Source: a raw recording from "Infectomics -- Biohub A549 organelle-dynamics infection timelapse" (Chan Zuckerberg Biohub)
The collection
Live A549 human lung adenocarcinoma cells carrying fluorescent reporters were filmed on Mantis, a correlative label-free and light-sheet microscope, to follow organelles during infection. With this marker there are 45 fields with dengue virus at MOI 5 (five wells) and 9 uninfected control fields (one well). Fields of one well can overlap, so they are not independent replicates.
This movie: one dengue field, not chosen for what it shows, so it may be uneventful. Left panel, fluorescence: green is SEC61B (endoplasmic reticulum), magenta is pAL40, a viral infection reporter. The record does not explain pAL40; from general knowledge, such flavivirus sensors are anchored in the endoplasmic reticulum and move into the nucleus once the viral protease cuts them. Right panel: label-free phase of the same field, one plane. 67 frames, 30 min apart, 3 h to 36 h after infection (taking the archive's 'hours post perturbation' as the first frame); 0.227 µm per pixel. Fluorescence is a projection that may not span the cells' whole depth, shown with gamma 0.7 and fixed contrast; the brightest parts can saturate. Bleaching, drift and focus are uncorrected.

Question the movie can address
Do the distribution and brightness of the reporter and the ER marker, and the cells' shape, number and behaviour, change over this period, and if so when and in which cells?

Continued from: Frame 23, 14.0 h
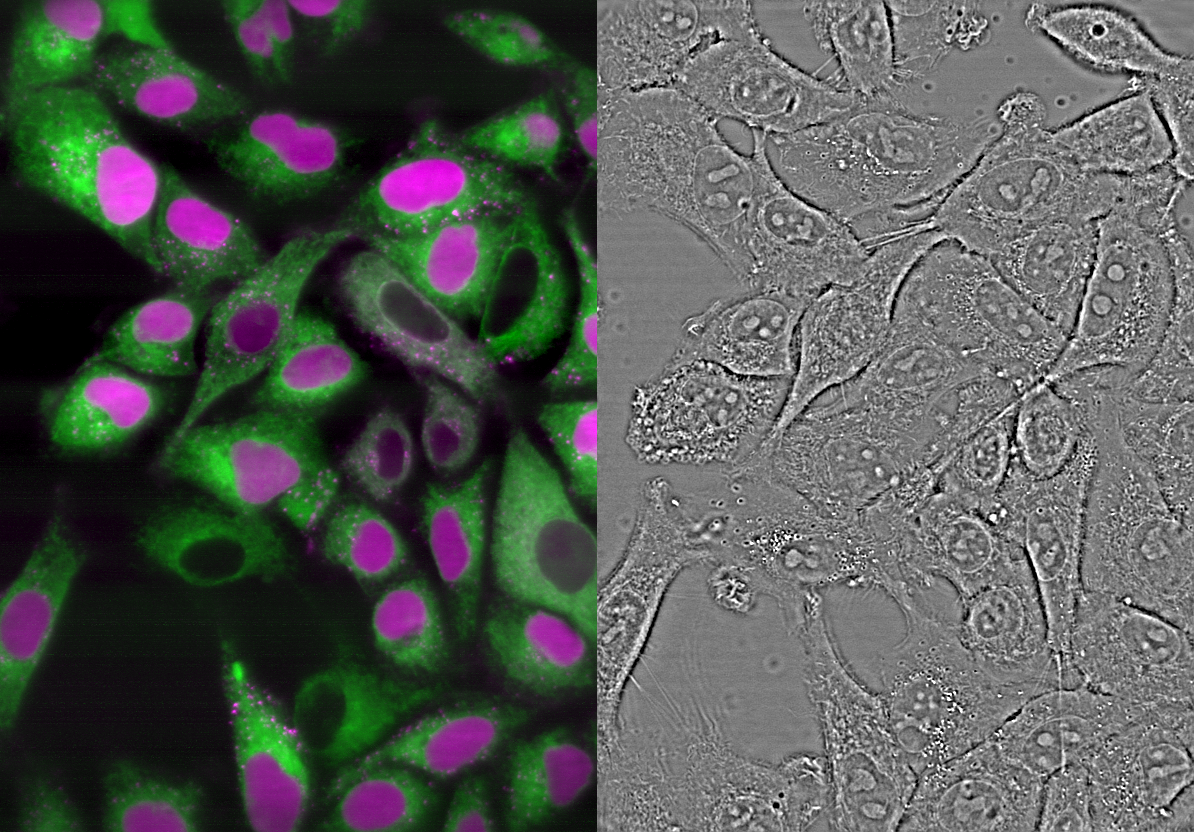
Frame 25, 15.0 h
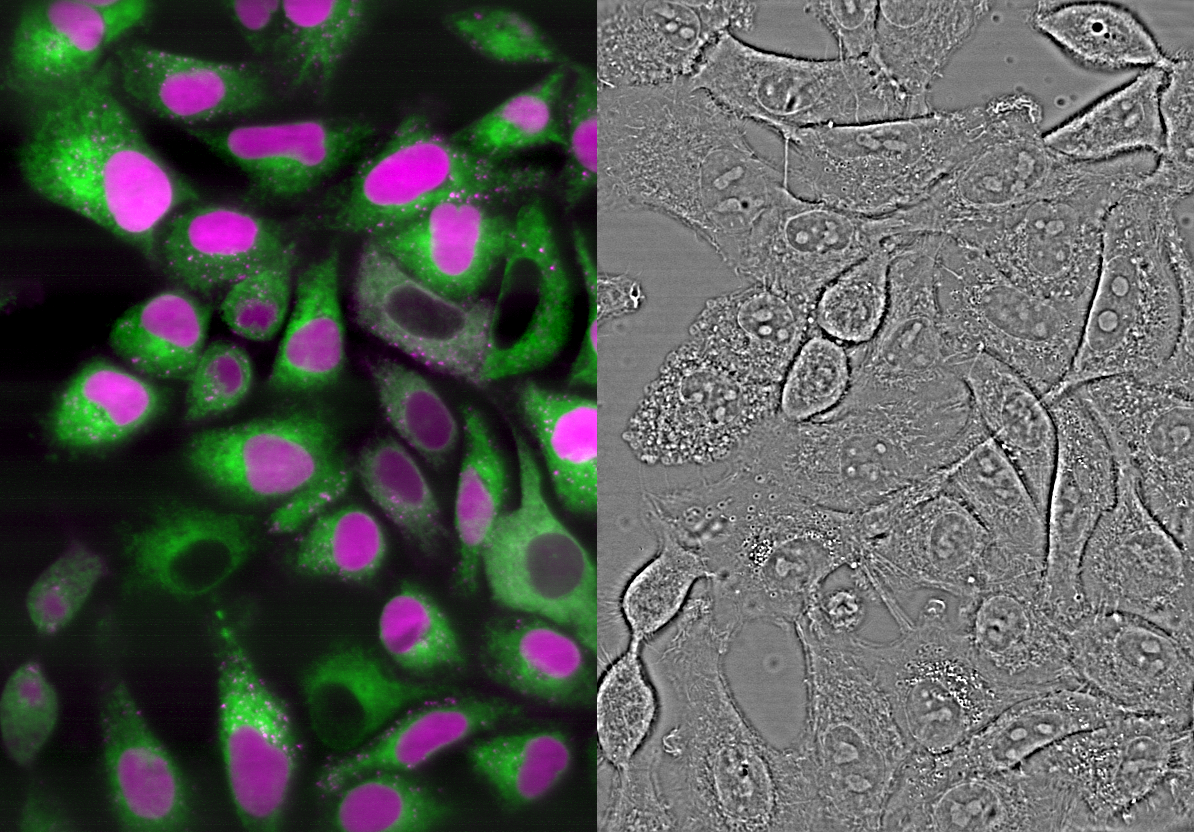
The cells are still dividing while viral protease reporting remains uneven. The central spindle cell, which had only weak nuclear pAL40, rounds at 14.5 h. Its nuclear outline disappears, while its puncta stay discrete. By 15.0 h it has two compact daughters with weakly labelled nuclei, again showing that mitosis alone does not load a nucleus with reporter.

The lower-left cell enters division with a pAL40-filled nucleus, loses that concentrated signal at 14.5 h, and becomes two bodies joined by a thin bridge by 15.0 h, probably in late cytokinesis. Its daughters' nuclear signal is only partly restored, so reimport is probably incomplete.

The two daughters born at 13.5 h re-spread, and their nuclei enlarge with a slight pAL40 gain, possibly early cleavage or delayed import. The elongated central and large right cells keep dim nuclei.

The cell below the leader gains a nuclear notch without dividing, so not all indentation is post-mitotic; dense perinuclear ER may press on it. No cell visibly dies.

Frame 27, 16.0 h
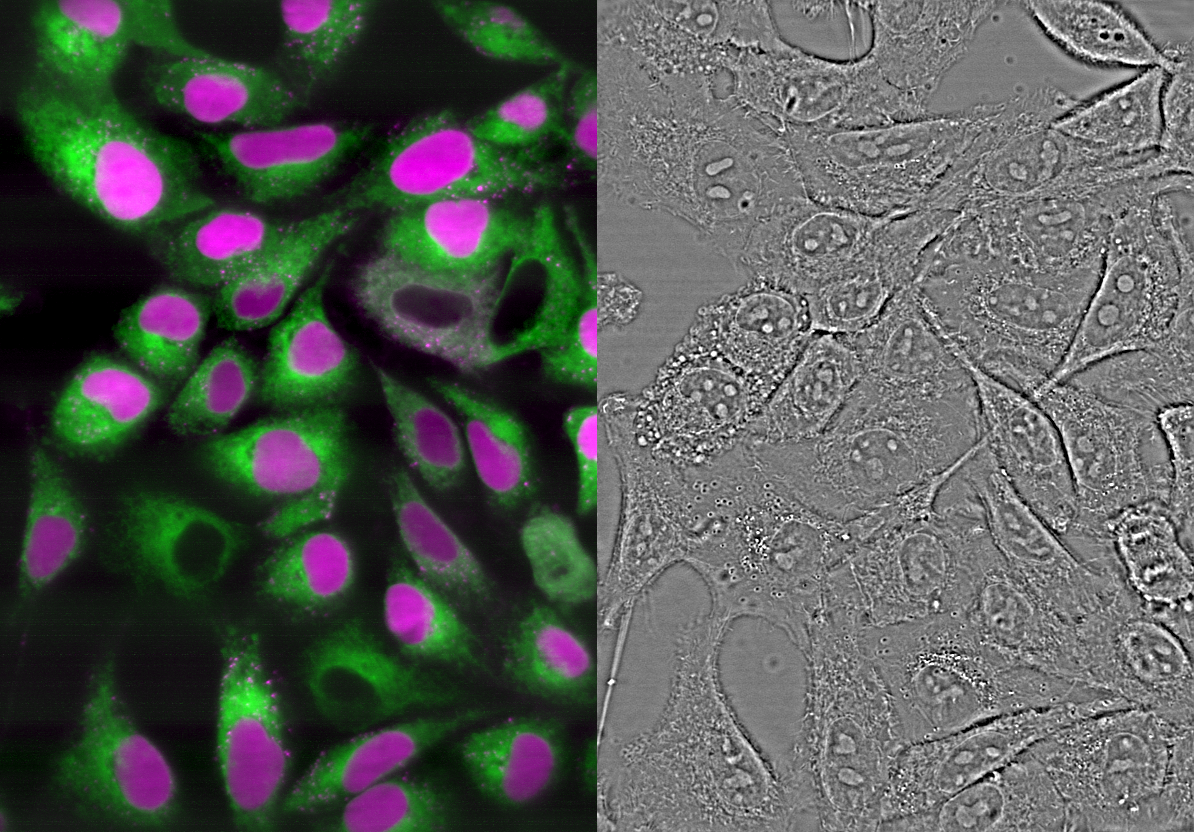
The large right-hand cell, one of the few still holding pAL40 on its ER, now appears to enter mitosis. At 15.5 h its body is retracting and SEC61B-positive folds cross its dim nucleus, as expected if the nuclear envelope is being pulled inward in prophase. By 16.0 h the cell is compact, with a blebbing margin and no nuclear outline. Early death could also produce the blebbing, so daughters are needed to settle this. Its pAL40 still overlaps SEC61B, giving no sign of cleavage.

The lower-left division confirms reimport: the upper daughter's nucleus refills by 15.5 h as it re-spreads, while its sister leaves the field. The central spindle cell's daughters also spread, yet their nuclei stay modestly labelled. The pair born at 13.5 h gains a little more nuclear pAL40, now favouring early cleavage over delayed import.

The notch below the leader largely smooths out, as does the elongated nucleus near the top, so these indentations are reversible and do not show lasting nuclear damage.

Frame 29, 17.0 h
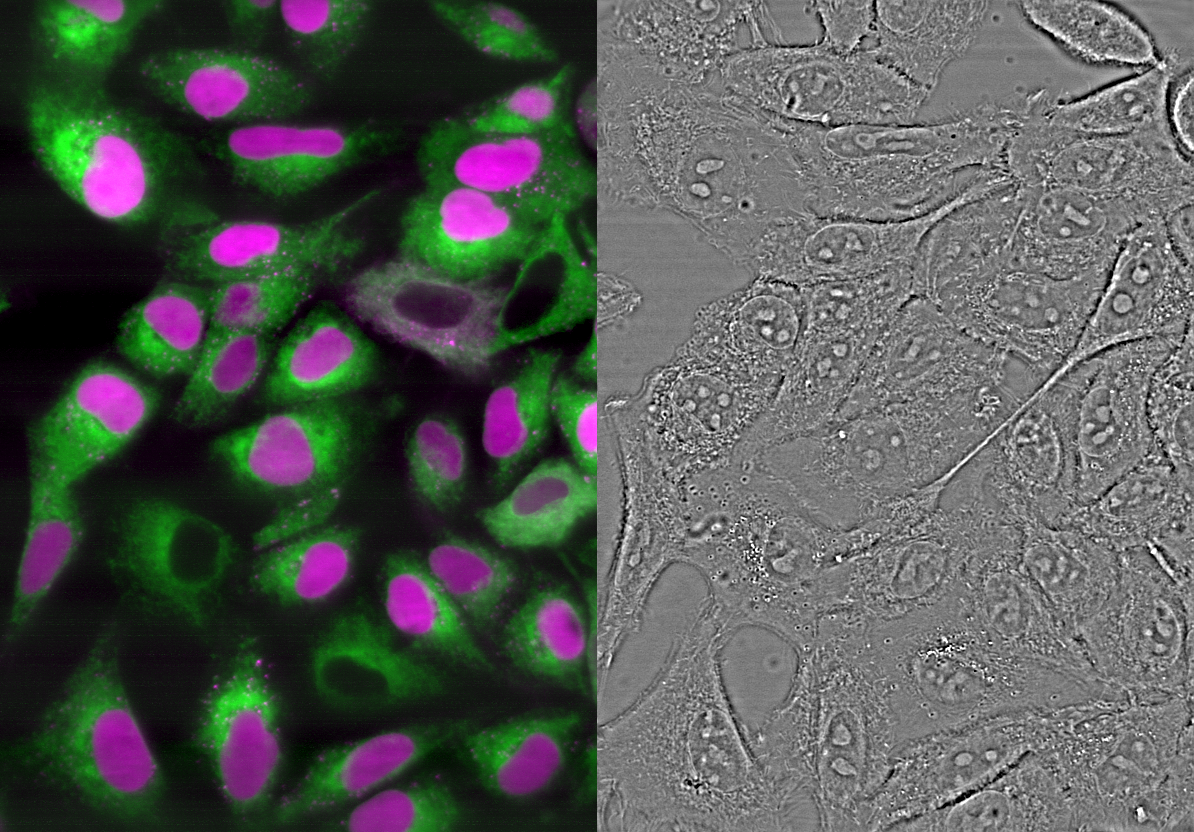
The right-hand cell was dividing rather than dying. At 16.5 h it re-spreads with a small reforming nucleus, and by 17.0 h a SEC61B-outlined oval nucleus is clear; its sister is probably the cell glimpsed at the field edge below it at 16.5 h. The visible daughter's nucleus holds more pAL40 than its mother's did, but much reporter still overlaps SEC61B in the cytoplasm. Early cleavage or reporter enclosed as the envelope reformed could explain this; only a continued rise would favour protease activity. The elongated central cell, which has not divided, keeps its dim nucleus and ER-like pAL40.

At the upper-right edge, another cell rounds by 17.0 h and its concentrated nuclear pAL40 disperses, probably as the envelope breaks down in mitosis, although early death remains possible. Below the leading cell, the bright nucleus becomes notched again as a neighbouring nucleus crowds it, so mechanical deformation is plausible. SEC61B shows no general collapse.

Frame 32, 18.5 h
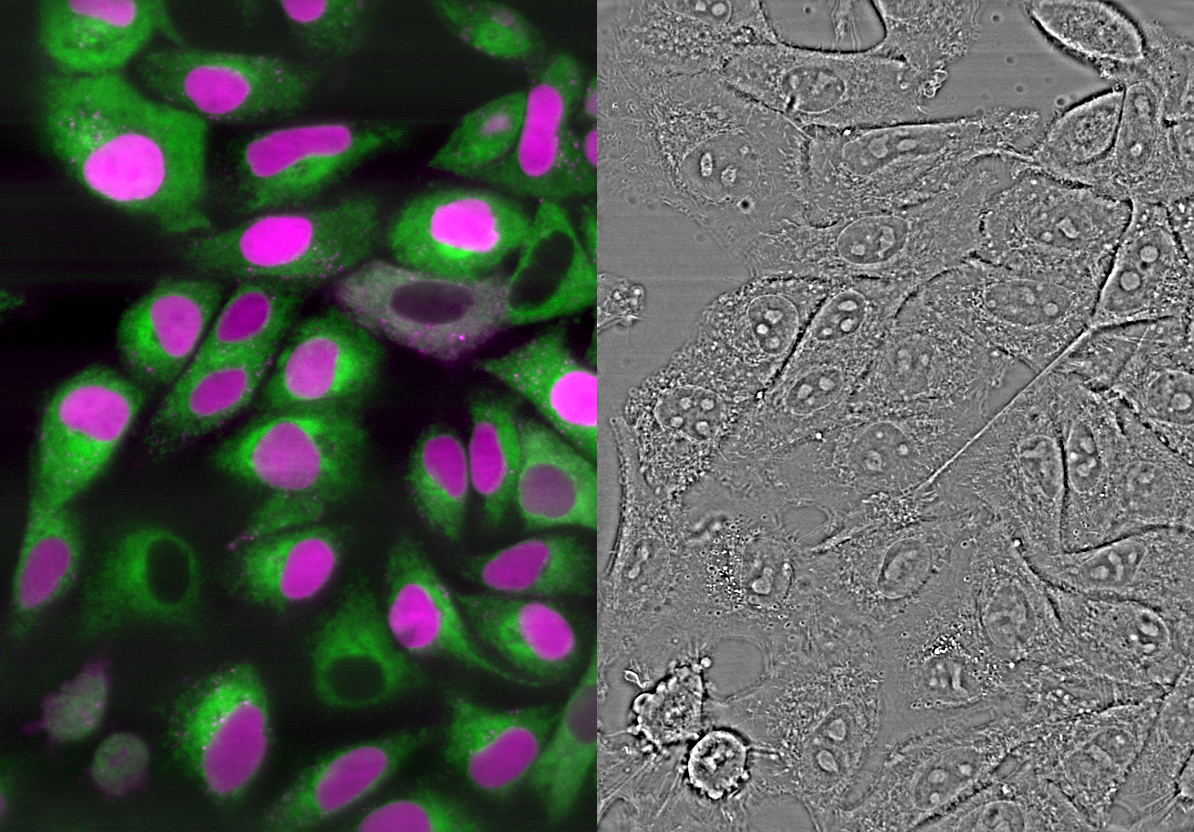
The lower-left cell now appears to divide, in a way that briefly resembles death. Its pAL40-filled nucleus is intact at 17.5 h. By 18.0 h the reporter has dispersed through an angular, retracting body around patchy central clearings, as when the nuclear envelope opens, and by 18.5 h two small, dim, blebbing bodies lie together. A split into just two bodies after reporter dispersal matches the earlier mitoses here, so late cytokinesis is more likely than apoptotic fragmentation, but spread daughters with nuclei are needed to settle it.

Protease activity keeps spreading. The recently divided right-hand cell continues to gain nuclear pAL40: its nucleus now exceeds its cytoplasm about 2.3-fold, against about 1.5-fold just after division and below one in its mother. This favours cleavage over reporter trapped at mitosis, although spreading contributes to the contrast. Its smaller neighbour also gains nuclear signal, while the elongated central cell still holds pAL40 on its ER.

At the upper-right edge, nuclear pAL40 returns by 18.0 h, favouring mitosis. The nucleus below the leader stays indented after its neighbour moves away, weakening the crowding explanation. The broad upper-left cell spreads and its dense ER patch evens out, showing reversible ER reorganisation rather than collapse.

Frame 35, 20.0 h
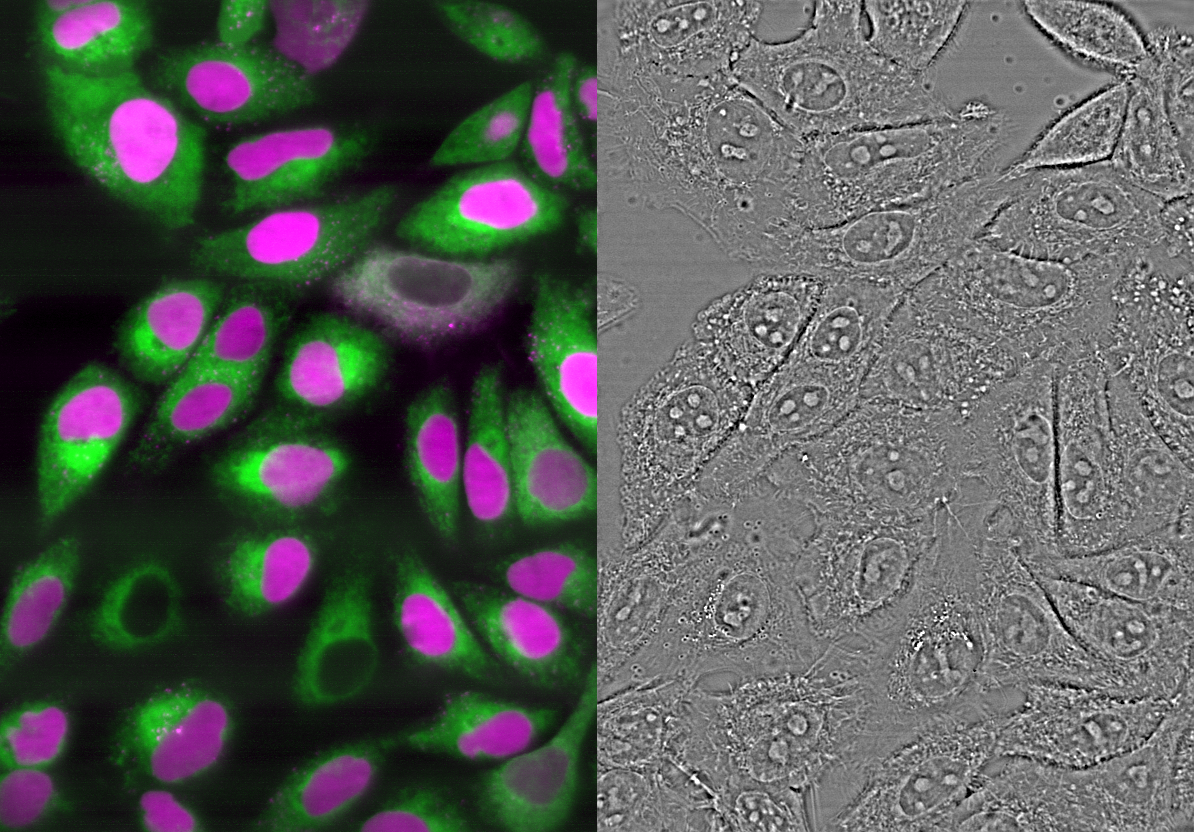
The lower-left cell completes its division: by 19.0 h its two blebbing bodies have become daughters with pAL40-filled nuclei, and both have spread. Dispersed reporter and blebbing are therefore poor evidence of death here. A cell at the top edge disperses its nuclear pAL40 by 20.0 h, again probably envelope breakdown in mitosis.

The pAL40-poor cell beside the elongated central cell migrates out of view. Its long tail holds on at an SEC61B-containing foot until 19.5 h, when the foot contracts into a clump; by 20.0 h it is gone, probably through adhesion release and rear retraction.

In many reporter-positive cells SEC61B concentrates on one side of the nucleus. Since 12.5 h about six in ten pAL40-filled cells have a perinuclear sector more than 1.8 times their median, against about one in seventeen before then and one in ten or fewer in uninfected cells. Viral ER remodelling is therefore the likelier cause, since flaviviruses including dengue gather ER into perinuclear replication compartments (PMC10754076), although thickness still contributes. The notched nucleus below the leader smooths again. The elongated central cell still keeps pAL40 on its ER, with no visible sign of cleavage.

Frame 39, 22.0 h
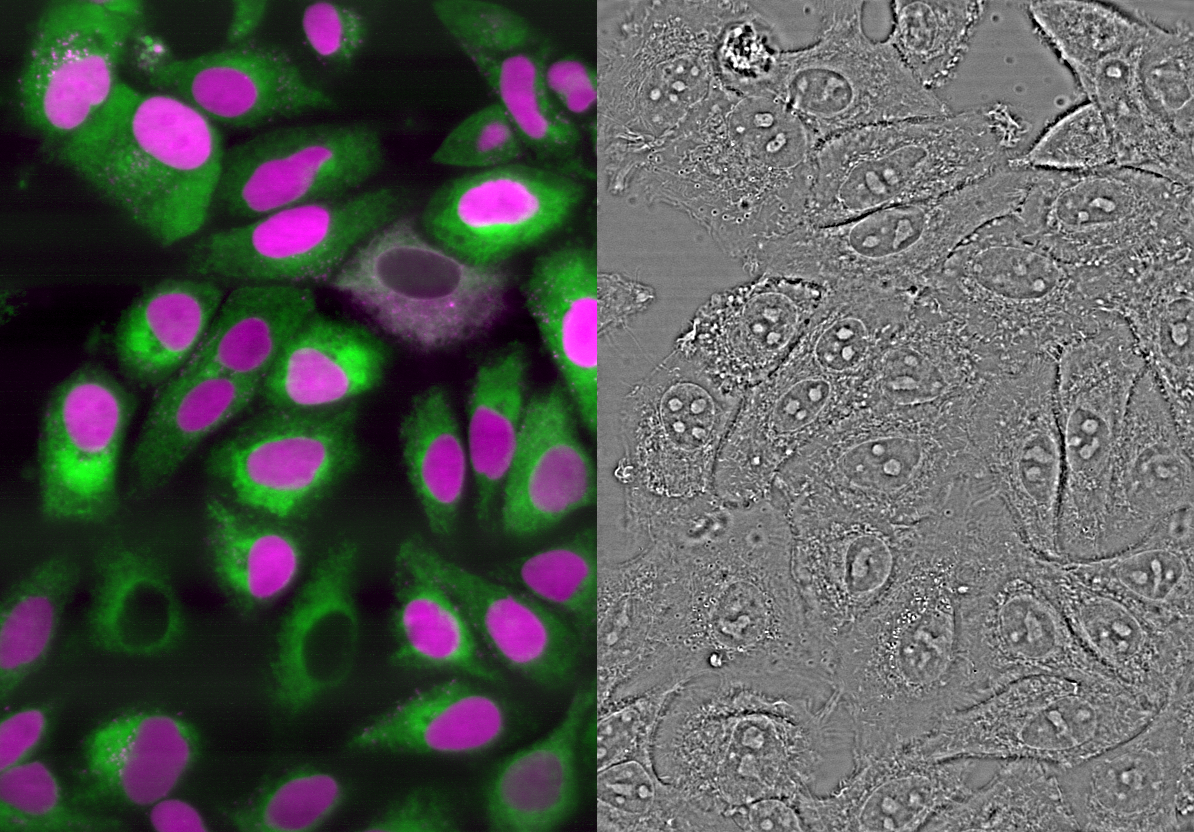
Most infected cells stay attached with filled nuclei, but the first convincing apoptotic-looking remnant now appears. At 20.5 h a grape-like cluster of SEC61B-containing blebs lies against the upper-left cell, and by 22.0 h it has condensed into a small, dark clump. Unlike earlier blebbing divisions, it never re-spreads or forms a nucleus. I cannot trace it to a living cell in view, so it may have arrived from outside, and its death cannot be tied to protease activity. The upper-left cell keeps its nucleus and shows more perinuclear puncta by 22.0 h; uptake of fragments is possible, but so is clustering of its own puncta.

The late-responding right-hand cell keeps converting: its nucleus exceeds its cytoplasm about 2.7-fold at 20.5 h and 4-fold at 21.5 h, without another division, which is strong evidence for continuing cleavage. The top-edge cell was probably in mitosis: a compact daughter with a pAL40-filled nucleus is visible by 21.0 h.

In the lower of the two central cells with one-sided ER, SEC61B spreads around the nucleus as the cell flattens, so this concentration can rearrange within two hours and partly reflects cell shape. The elongated central cell still excludes most pAL40 from its nucleus, so it remains without visible cleavage.

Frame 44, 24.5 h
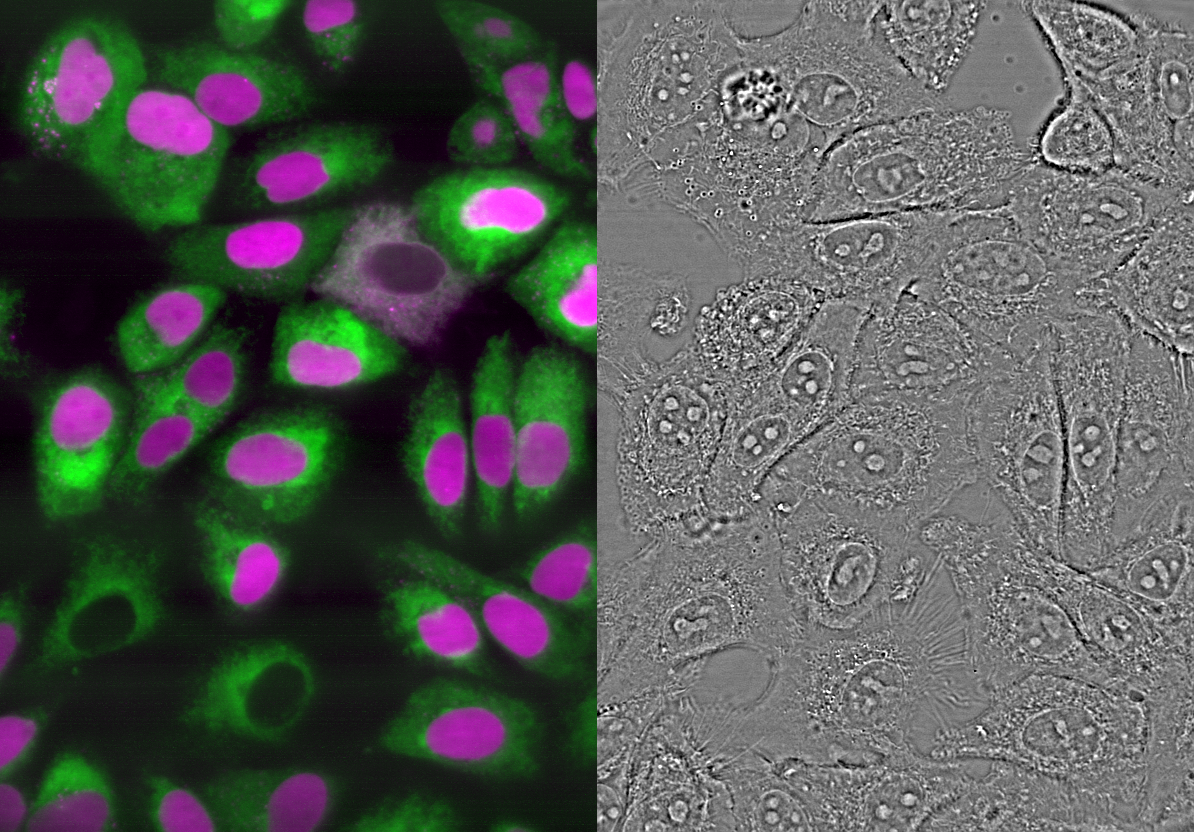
The infected cells stay alive and attached, but division may be slowing: no clear mitosis appears in these 2.5 h, after frequent divisions earlier. Viral stress, crowding or chance in one field could explain this. The small cell at the upper right contracts by 24.5 h with its nucleus still labelled, so it may be rounding for mitosis or only retracting. The right-hand cell's nucleus now exceeds its cytoplasm about 5-fold in pAL40, so it has joined the clearly cleaving cells hours after its neighbours.

Dense SEC61B now repeatedly faces flattened or notched nuclear edges, in the bright upper-right cell, a central cell and a lower-right one. Dengue concentrates ER beside the nucleus (PMC10754076) and Zika rearranges the cytoskeleton around it (PMC10766649), so an infection effect is plausible for the ER. The notches themselves are weaker evidence, because earlier ones smoothed out and uninfected nuclei also become indented.

The elongated central cell retracts its tail and keeps pAL40 on its ER; any nuclear gain is too slight to call cleavage. One pAL40-poor cell migrates leftward, leaving radial retraction fibres, so adhesion and motility still work. The apoptotic-looking clump persists but loses visible SEC61B, consistent with degradation, though it may lie outside the projection.

